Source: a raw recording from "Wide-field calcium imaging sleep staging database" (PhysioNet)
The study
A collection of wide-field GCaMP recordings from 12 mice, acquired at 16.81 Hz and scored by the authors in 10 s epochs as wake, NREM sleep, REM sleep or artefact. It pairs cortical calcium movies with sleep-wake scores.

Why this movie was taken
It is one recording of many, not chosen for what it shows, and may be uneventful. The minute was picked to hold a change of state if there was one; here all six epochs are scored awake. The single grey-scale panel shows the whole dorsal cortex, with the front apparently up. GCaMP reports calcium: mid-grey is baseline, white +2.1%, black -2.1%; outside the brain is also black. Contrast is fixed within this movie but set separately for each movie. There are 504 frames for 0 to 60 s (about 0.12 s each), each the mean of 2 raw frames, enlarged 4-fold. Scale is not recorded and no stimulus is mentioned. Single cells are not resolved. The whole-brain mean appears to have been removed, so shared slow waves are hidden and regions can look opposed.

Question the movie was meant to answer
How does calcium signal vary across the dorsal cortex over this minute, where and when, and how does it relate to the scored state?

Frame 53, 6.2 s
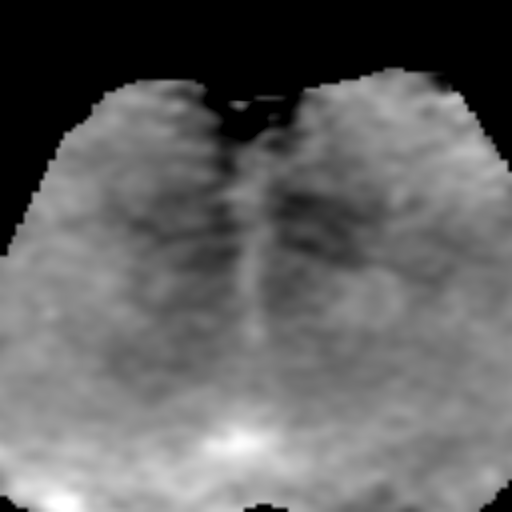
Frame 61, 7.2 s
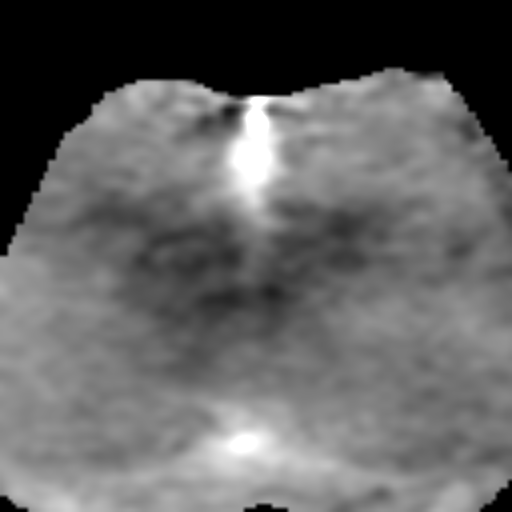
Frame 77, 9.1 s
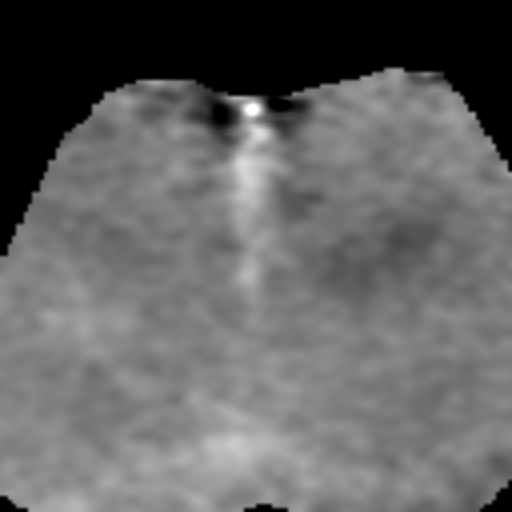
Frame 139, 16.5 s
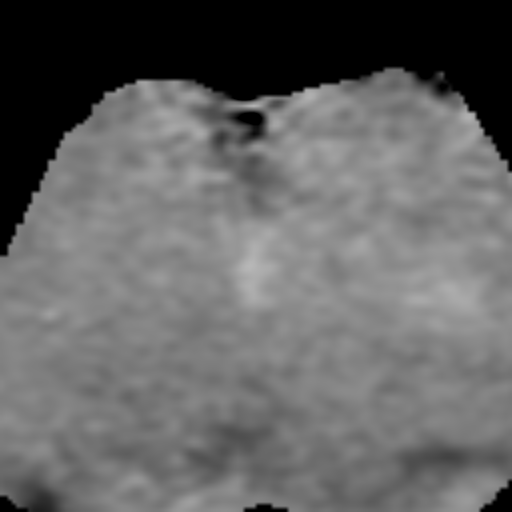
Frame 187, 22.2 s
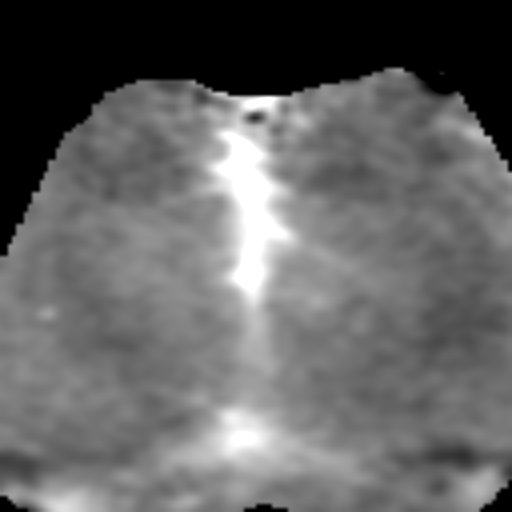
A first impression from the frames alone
After each large venous surge a low area starts beside the midline and spreads back and outward. Low tissue appears next to the sinus at 5.7-6.2, 23.0-23.4 and 57.1-57.3 s, then occupies broader or more posterior-lateral limb areas at 6.8-8.3, 23.9-24.6 and 57.7-58.1 s. The texture changes too: the first dip carries branching, vessel-like lines at 6.2-7.2 s, while the 24.3-24.6 s patches are smooth and compact. This suggests two overlapping components, perhaps an early vascular or displacement part near the veins and a later blood-volume or firing decrease in limb cortex. Activity-driven arterial dilation would be expected first at the active tissue, so a start beside the midline is not simply explained. At 57.3 s the low crosses the sinus itself, unlike the earlier episodes.

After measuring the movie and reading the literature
Dimming starts medially; masking explains some spread
After three bouts of probable movement in one mouse, the cortex dimmed first beside the midline, with vessel-shaped dark lines, and later over the limb areas; longer-lasting limb activity can account for the apparent outward spread in some bouts but not in all, and the cause is untested.

The cause is untested: there is no haemoglobin map, calcium-blind fluorophore or record of movement. What is seen is an order of events, in 3 of 3 bouts of this movie and 1 of 1 in a second recording of the same mouse. The large midline veins and rear confluence brighten, limb cortex brightens, tissue beside the midline falls, and limb cortex reaches its minimum 0.5-0.8 s later. Single bouts are weak: only the third exceeds what quiet windows give by chance. A backward component is strong only in bout two and the second recording.

Vessel-shaped dark lines appear early in all three bouts, not only the first. A line pattern from the second recording picks out all three bouts and nothing in quiet time. The lines last seconds with a constant sign, which suits absorption by blood better than displacement, though displacement may add to the first frames. They lead the limb minimum by 0.4-0.8 s.

Does the dip travel, or is it hidden for longer where limb calcium stays high? At 57.3 s outer limb cortex is raised while medial cortex is already low, a difference of over 1% that removing a whole-brain mean cannot create. Holding early activity constant removes the outward order of half-depth times in bout one and in the second recording and halves it in bout three. In bout two the order grows stronger instead. The order of minima also survives in bouts two and three. The test is partly circular, because a late fall itself raises measured early activity, and my earlier low-activity comparison in bout one was no more than a matched narrowing of distance would give. Masking therefore explains some of the spread, not all. I favour a vascular dip plus masking at about 60%, with a true medial-first order of dilation at 25%.

The midline also falls in the first bout and in the second recording, so the 57.3 s crossing is not special.

The pattern is not shown in a second animal. Of nine venous surges detected in five other movies, one is clear and one weak, both in this mouse; none passed the depth rule, and the detector missed one of three known surges here. In mouse Ms1 medial tissue dips last.

No source paper was found. The nearest paper opened shows raw GCaMP fluorescence falling as blood volume rises; others show movement-linked changes in GFP and in veins near the sinus. The remainder is a medial-first order in one mouse, a new case of a known kind.

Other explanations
1. Real medial-to-limb order of vessel dilation, 25%. For: dip 2 keeps its order (0.65 after activity is held constant), dip 3 keeps half, time of minimum keeps 0.41-0.49 in both; vessel lines lead limb minima by 0.4-0.8 s. Against: dip 1 half-depth and fc3 lose it; 7 of 9 surges elsewhere and Ms1 by hand do not show it.

2. Displacement or focus change as main cause, 8%. For: probable movement, jumping bands at the back edge, no raw baseline image to test against. Against: slow smooth decay, constant sign, repeat across recordings. Part of the first frames may be displacement.

3. Outward-spreading fall in firing, 7%. For: late dip 2 patches are smooth and limb-shaped; a limb dip also follows limb activity at 31.2 to 32.6 s with a modest venous rise. Against: vessel-shaped lines. A neural part of the late dip is not excluded.

4. Whole-brain mean removal: alters level, depth and threshold times, not the medial-lateral difference within a frame.

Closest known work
Nearest opened: PMC5648115 (passages). Mouse GCaMP wide-field; raw fluorescence rises then falls as blood volume grows, haemoglobin rising about 2 s after stimulus. Same: delayed fall in limb cortex. Differs: hindpaw stimulation under anaesthesia, corrected trace stays positive, no spread in passages read. Left as new: only the medial-first order with vessel lines in awake bouts of one mouse.
PMC12119086 (passages): GFP changes at locomotion onset and tracks vessel diameter inversely. Same: vascular fluorescence change with movement. Differs: V1 and ACC windows, no medial-to-limb sequence in passages read.
PMC11931294 (passages): locomotion gives an early haemoglobin fall in veins near the sagittal sinus, then a rise in whisker cortex from about 2 s. Same: large veins first. Differs: no GCaMP, small window.
PMC11209646 (passages): frontal medial haemodynamics correlate negatively with arousal, posterior areas positively. Differs: correlation maps, voltage sensor.
PMC7758068 (abstract only): general relevance.

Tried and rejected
Duplicate frames: rejected. One fixed map: leaves a structured second component in dips 1 and 3. 'Texture differs between episodes': rejected as stated; vessel texture is early in all three dips and weakens within each. 'Only 57.3 s crosses the sinus': rejected. Constant peak-to-minimum lag: seen in dip 3 bands, not upheld by blocks, where peak time predicts minimum time beyond distance only in dip 2. Single-dip gradients as significant: rejected for dips 1 and 2. My first claim that the spread is mostly masking: narrowed after a check.
Could processing have made it? Mean removal changes level and threshold times. Averaging 2 frames limits timing to about 0.12 s. The half-fall lag in dip 1 (0.2 s) is only about two frames. One minute was excerpted, so the bout sample is small. Fixed contrast clips few pixels (under 0.2%). An incomplete or excessive haemoglobin correction could produce the whole dip, and is part of the preferred account.

